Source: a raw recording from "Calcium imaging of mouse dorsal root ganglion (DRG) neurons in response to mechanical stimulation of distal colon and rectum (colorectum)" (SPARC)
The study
The authors record DRG sensory neurons while stimulating the attached distal colon and rectum mechanically (distension, mucosal shear) and chemically (acidic hypertonic solution, inflammatory soup), to characterise colorectal afferents and map where they lie.

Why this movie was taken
It is one of many recordings, not chosen for its content. It shows the S1 ganglion of a female mouse (25.9 weeks, saline group), live ex vivo and still connected to the colorectum. VGLUT2 neurons express GCaMP6f (brighter when calcium rises); widefield. The stimulus, read from the file name, is probably graded distension (15 to 60 mmHg steps); onset times are not recorded. Only a small share of the neurons serve the colon. Top: fluorescence, reduced in size. Bottom: same field, aligned, each spot's rise over baseline relative to its surroundings (black none, white 9%), lightly smoothed in space and time; field-wide changes are hidden, and focus shifts, movement or debris can light it up. Rings or crescents there when the tissue shifts are probably dust on the optics. 175 frames, about 0 to 35 s (timed from this mouse's other recordings); one frame in 12 kept, so brief events can be missed. Scale not recorded.

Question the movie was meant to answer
Do any neurons in this ganglion change their calcium signal during the recording, and if so which, when and how?

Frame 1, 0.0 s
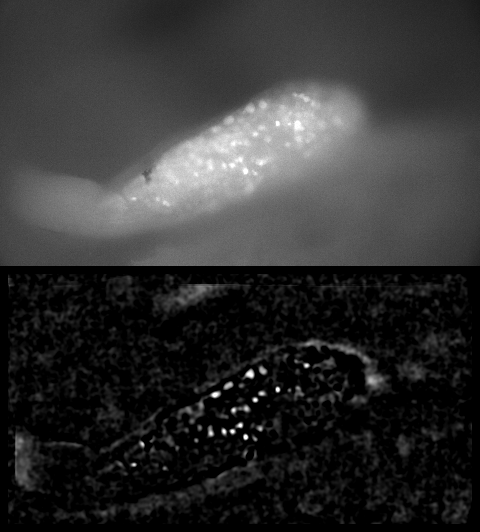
The S1 ganglion houses the cell bodies of sensory neurons whose peripheral axons reach pelvic targets, including the colorectum, and whose central axons enter the sacral cord. When stretch opens mechanosensitive channels in a colorectal ending, spikes travel up the axon. As they invade the soma, voltage-gated calcium channels open, and GCaMP6f brightens within a fraction of a second, then fades more slowly as calcium is cleared. VGLUT2 marks most glutamatergic afferents, so skin, muscle and bladder neurons are probably labelled too; distension should recruit only a scattered few.

At the outset, the ganglion is packed with dimly fluorescent somata and a minority of much brighter ones, tapering into a nerve or root that shows no distinct cell bodies. Resting brightness alone does not show firing: it also reflects GCaMP level, depth and cell health, and persistently bright cells may be calcium-loaded or damaged.

About twenty somata, in the middle of the ganglion and along one edge, already sit above their own baseline. They could be recovering from earlier activity, but so many rising together, with the ganglion's rim also lit, fits a focus or position difference at least as well. Later frames must show whether individual cells rise and decay independently.

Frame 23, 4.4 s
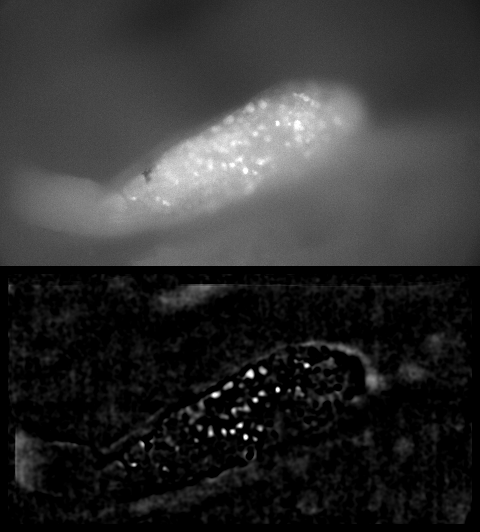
No neuron visibly starts or stops responding over these 4.4 s. The same twenty or so somata, in the middle of the ganglion and along one edge, stay raised by about the same amount, and no further cell joins them.

That steadiness weakens the idea that they are recovering from earlier firing. GCaMP6f itself lets go of calcium in under a second, and although DRG somata can take several seconds to clear a large load, cells recovering from a burst should fade at least partly, each at its own rate. Tonic firing could hold calcium on a plateau, but it would have to be equally steady in all these cells, and the ganglion's rim, which shows no distinct somata, holds its signal just as constantly. A fixed difference in focus or tissue position from the baseline is therefore the likelier cause.

There is no sign yet of afferents being recruited by distension. Either the stimulus has not begun, or it has not engaged visible neurons here.

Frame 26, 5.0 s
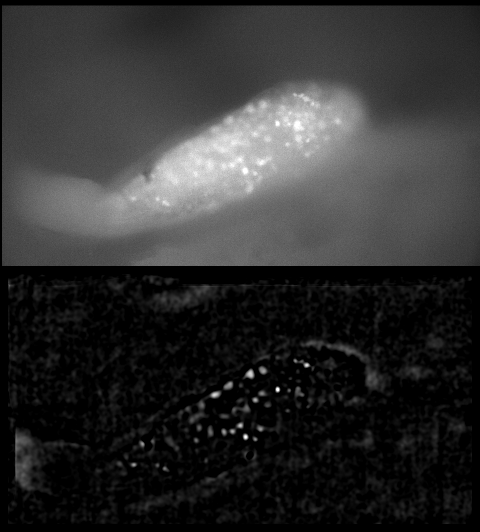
The ganglion itself has moved, probably tilting or shifting in depth, and no neuron shows a convincing calcium response. Within about 0.2 s the tissue shifts sideways. Somata in the middle of the ganglion then blur into their neighbours, while those toward its rounded end become crisper. A dark speck on the surface, which holds no GCaMP, softens too, so focus has changed.

The raised somata now fade together, and the ganglion's rim and the area outside it fade with them. Calcium clearance would run at a different pace in each neuron and leave cell-free edges alone, so this supports the earlier view that their elevation was mainly a focus or position difference. A few small somata near the rounded end gain slightly, but they lie where focus improved.

Distension beginning could have tugged the ganglion through its attached nerve, though a bump or fluid flow would do the same. Afferent recruitment would need a cell that keeps rising once the tissue settles.

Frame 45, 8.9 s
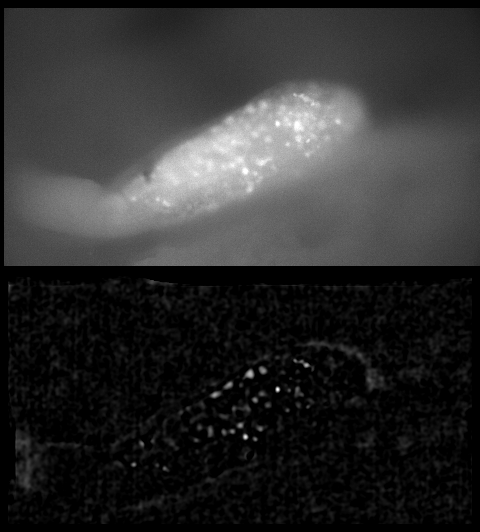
No neuron is recruited over these four seconds. After the abrupt movement the ganglion is not released; it creeps on in the same direction, adding nearly half the jolt's distance again, and no soma makes the independent, sustained rise that would mark a distension-sensitive afferent. The row of somata along the ganglion's edge and the brightest cells in the middle keep most of their elevation, while several fainter ones toward the nerve sink gradually.

That loss is probably not calcium clearance. The nerve end, the ganglion's rim and a patch of background well away from the ganglion fade over the same seconds. Axons in the nerve could carry GCaMP, but the distant background could not be reporting their calcium. Slow creep carrying the tissue further from its starting position and depth explains all of these better, though it cannot exclude a small decay in individual cells.

A jolt that is held and creeps onward looks more like a sustained pull than a bump, which would usually spring back. If the pull is distension, it has either not reached threshold for the colorectal afferents visible here, or their responses are too small or brief to see.

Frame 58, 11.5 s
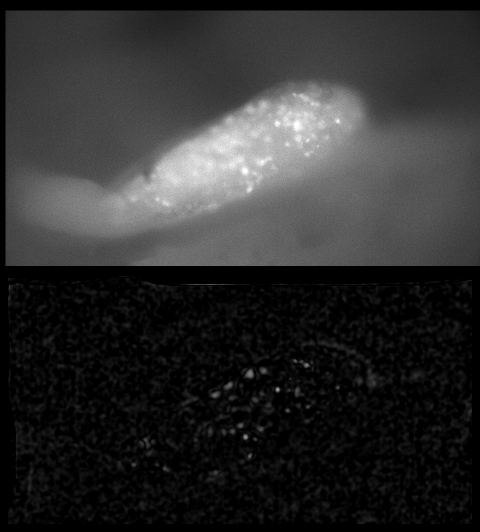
The ganglion springs part of the way back at about 9.6 s and is pulled away again at about 11.1 s, and no neuron shows a convincing calcium response. In the recoil the raised somata strengthen slightly, together with the nerve end and background outside the ganglion. By 11.5 s nearly all have dropped together, most of it within the last 0.4 s. Many separate neurons would not clear calcium in such lockstep, and cell-free tissue would not follow them.

The second pull repeats the first: the dark surface speck softens while small somata toward the rounded end and lower edge sharpen. A few of these gain slightly, as refocusing would predict, so they are not yet candidate afferents.

The first pull was held for about 5 s and then released for about 1.5 s. In earlier work with this kind of preparation, computer-controlled valves distended the colorectum in 5 s steps, with nifedipine in the bath, which should suppress gut contraction (PMC6513768). These pulls are therefore probably distension steps transmitted through the nerve, although no pressure trace confirms it. If so, a low-threshold muscular afferent should respond to each step, and none is visible.

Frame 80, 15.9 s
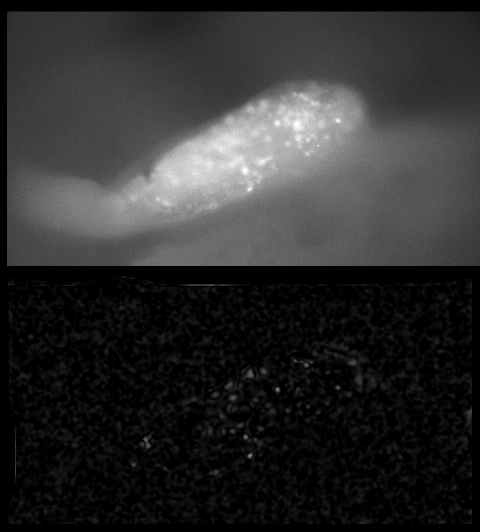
No neuron is recruited over these 4.4 s. Instead, the somata along the ganglion's edge and several in the middle lose more of their elevation, this time gradually and with no new jolt. A few small bright somata toward the lower edge hold theirs better. Such uneven fading could reflect cells clearing calcium at different rates. However, the somata toward the nerve also soften in the fluorescence, the signal around the rounded end changes shape, and the ganglion creeps slightly further in the direction of the second pull, so slow tilting while that pull is held is more likely.

The strongest remaining signal beside the nerve is a branched patch at the notch, exactly where the dark surface speck lies. It grows slightly stronger, but it has the speck's shape, not a soma's: as the speck blurs, its shadow fills with light from the tissue around it.

Two pulls have now been applied without a sustained rise in any visible neuron. If they are pressure steps, any colorectal afferents here stayed below threshold, responded too weakly or briefly to detect, or lie out of focus.

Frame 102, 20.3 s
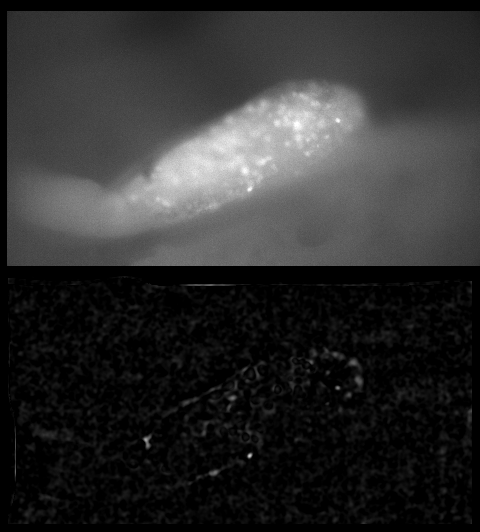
The ganglion is released again at about 16.1 s and pulled a third time at about 17.7 s, and no neuron shows a convincing calcium response. During the release the somata along the edge and in the middle are raised again, as elastic recoil into focus would produce. By 18.1 s they collapse together into dark-centred rings, as blurred cells would, and the outline of the ganglion lights up with them.

Two small bright somata, one on the lower edge and one near the rounded end, do the opposite: they jump with the pull and hold to 20.3 s. Sustained afferent firing could do this. However, the lower one had dipped while the others rose, the speck patch at the notch did the same, and since 11.5 s its spot has narrowed as its peak climbed by about a quarter, leaving its total light almost unchanged. Calcium entry would add light, so this cell is coming into focus.

The second pull, like the first, was held for about 5 s with a release of about 1.5 s before the next. That clockwork timing strengthens the case for distension steps and makes bath flow or a spontaneous gut rhythm less likely; none visibly recruits afferents.

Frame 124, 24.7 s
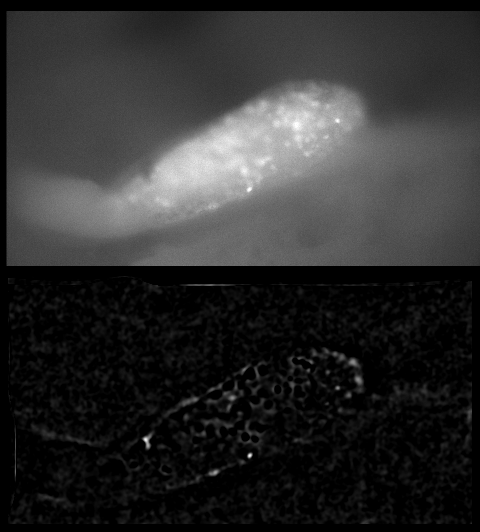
The ganglion is pulled a fourth time at about 24.1 s, and no neuron shows a convincing calcium response. It is nearly steady until 22.5 s, then recoils partly: by 23.3 s the outline fades and a few somata along the edge and in the middle refill. The new sideways shift is no larger than the third and less than half the first, but it carries the tissue furthest from its starting focus. By 24.7 s dozens of somata have fallen below their surroundings, while the spaces between them and the borders of ganglion and nerve brighten. So many cells could not clear calcium together in under a second; the somata blur in the fluorescence, so defocus is spreading their light into the gaps.

The two small somata that held after the third pull weaken at 23.3 to 23.9 s and recover with this one, as does the speck patch. That further weakens the case for sustained afferent firing.

Four pulls now repeat, the first three each held about 5 s and followed by about 1.5 s of release. That is the number expected for steps of 15, 30, 45 and 60 mmHg, so this is probably the highest step, which should engage high-threshold as well as low-threshold muscular afferents. None is visible, but defocus this strong could hide small responses.

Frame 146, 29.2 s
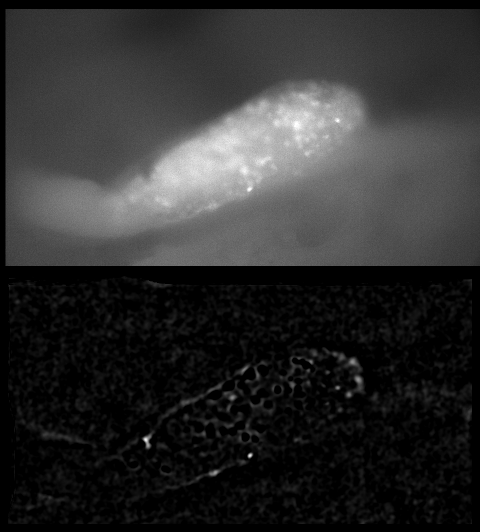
The fourth pull is held until about 29.0 s and released by 29.2 s, with no neuron recruited during it. Through the hold, dozens of somata remain below their surroundings with brighter gaps between them, and none climbs out of that pattern. The ganglion and nerve borders strengthen slightly, as slow creep in depth would produce. At 29.2 s the ganglion springs partly back and the nerve border fades within about 0.4 s, too fast and too far from any soma to be calcium clearance.

The hold, again about 5 s long, is a useful test: a slowly adapting colorectal afferent under maintained distension should build or keep a rise of its own, then decay after release. The small bright soma on the lower edge does stay raised through the hold and loses a little on release, as tonic firing could produce. But the speck patch at the notch, where there is no cell, does the same, and the soma's spot is at its narrowest during the hold with no gain in total light.

Any colorectal afferents here are therefore silent, too weakly active to detect, or hidden by the defocus.

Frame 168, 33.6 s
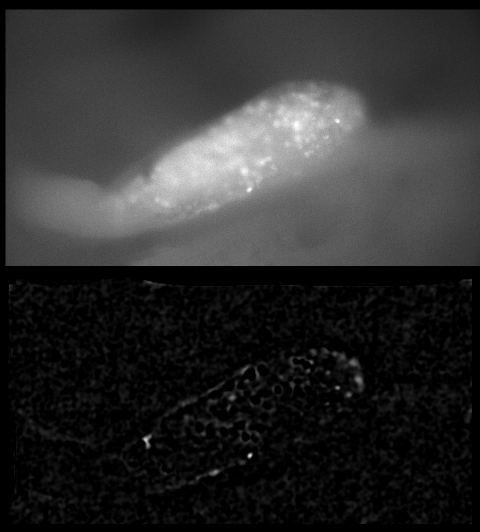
No neuron is recruited in this stretch, and the ganglion rests where the release of the fourth pull left it. The recoil is nearly complete by about 29.8 s: somata in the middle and near the nerve that had fallen below their surroundings come part of the way back, and the borders weaken with them. Cells and cell-poor borders recovering together fits refocusing better than calcium entering neurons.

No fifth pull comes. The nerve border strengthens briefly near 31.4 s, about when one would be due, but the ganglion does not shift and the somata do not change with it. A rhythm that stops after four equal holds fits a finished distension series better than gut contraction or bath flow, which would be expected to continue.

No soma decays after the release as a neuron that had been firing should. The small bright soma on the lower edge stays raised after the pull has ended, and so does the speck patch, so a lasting change in focus explains both better than a distension response. Small, brief or out-of-focus responses could still have been missed.

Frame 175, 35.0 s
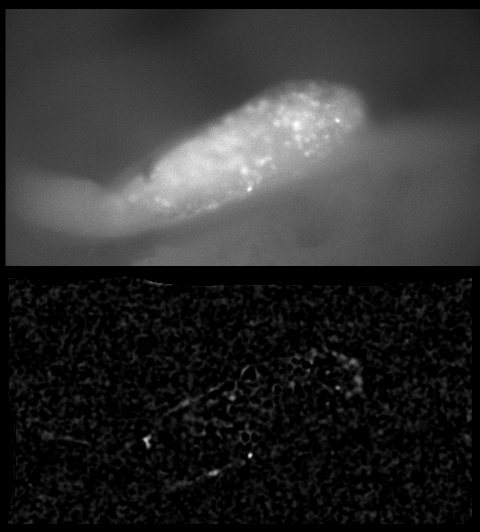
No neuron is recruited in the final 1.4 s, and the ganglion no longer moves. It stays between its fourth pulled position and its starting one: many somata in its middle remain dark-centred, while most of those near the rounded end stay slightly raised along with the rim. The release has therefore not returned the tissue to its original focus. The nerve border firms up slightly from about 34.6 s, where no soma lies. Together with the extra speckle at 35.0 s, which covers cell-free background too, this is probably because smoothing has fewer frames to average at the end, so it is not new firing.

The small bright soma on the lower edge and the speck patch at the notch both still hold. The soma's light is concentrated in a sharper spot without growing in total, which argues against tonic firing, although a small calcium change beneath the focus change cannot be excluded.

The recording therefore ends without a convincing calcium response. It does not show that colorectal afferents were silent, because every pull also shifted the focus and could have hidden small signals that kept the same timing.

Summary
The S1 ganglion holds sensory somata whose peripheral axons reach the colorectum and other targets. Stretch-evoked spikes that invade a soma should admit calcium and brighten GCaMP6f quickly, with slower decay. Distension should therefore make scattered cells rise and fall independently.

Instead, the somata changed as a group. Twenty or more, along one edge and in the middle, began above baseline and stayed steady to 4.4 s. The ganglion was then pulled four times, at about 4.6, 11.1, 17.7 and 24.1 s. Each pull was held for about 5 s and then partly released, with about 1.5 s before the next; after the last release at about 29.2 s it stayed still. Raised somata dimmed with each pull and partly recovered with each release, and dozens fell below their surroundings in the fourth as light spread into the gaps. Cell-poor borders changed at the same moments, so displacement and defocus explain this better than calcium clearance.

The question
This movie answers the question only partly: no neuron shows a convincing calcium response. One shared pattern, following the pulls and releases, accounts for most of the change across some 160 bright spots, and once the shared movement patterns are removed no spot departs by more than about 2%. Test rises added to the data show the limit: a brief 3% rise at every pull would have stood out, but a steady 3% rise at the last pull alone would usually have been missed. The best single candidate, the small soma on the lower edge raised from about 11.5 s to the end, came into focus: its peak climbed as its spot narrowed while its total light did not grow, and the dust speck's fading shadow at the notch followed the same course. Small, defocused or very brief responses cannot be excluded.

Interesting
1. The pulls probably report the distension itself. Four holds of about 5 s match the 5 s steps of 15 to 60 mmHg used earlier with this kind of preparation (PMC6513768), and a second recording of this ganglion and one of another mouse's L6 ganglion show the same holds and gaps. The bath there contained nifedipine, which makes gut contraction unlikely. The timing is fairly certain; the pressure at each step is inferred. A synchronised pressure trace would settle it, and distending with the nerve slackened or anchored would separate pull from firing.

2. In the L6 recording two neighbouring somata fill during some of these holds and empty between them, so such responses can be seen despite movement. Their absence here fits a sparse S1 supply: in that earlier work only 8.3% of responding colorectal afferents were in S1, and about a fifth of those were mucosal neurons that ignore distension. Whether this focal layer holds any colorectal neurons is unknown. Retrograde tracing from the colon, and volumetric imaging with a calcium-insensitive red reference, would test this.

3. A minority of somata, many of them small, are very bright without visible transients. They may express more GCaMP, lie nearer the focal plane, or be calcium-loaded and unhealthy. The brightness is clear, its meaning uncertain. Depth stacks, a viability dye and a final high-potassium challenge would test this, and would also show whether the quiet cells can respond.

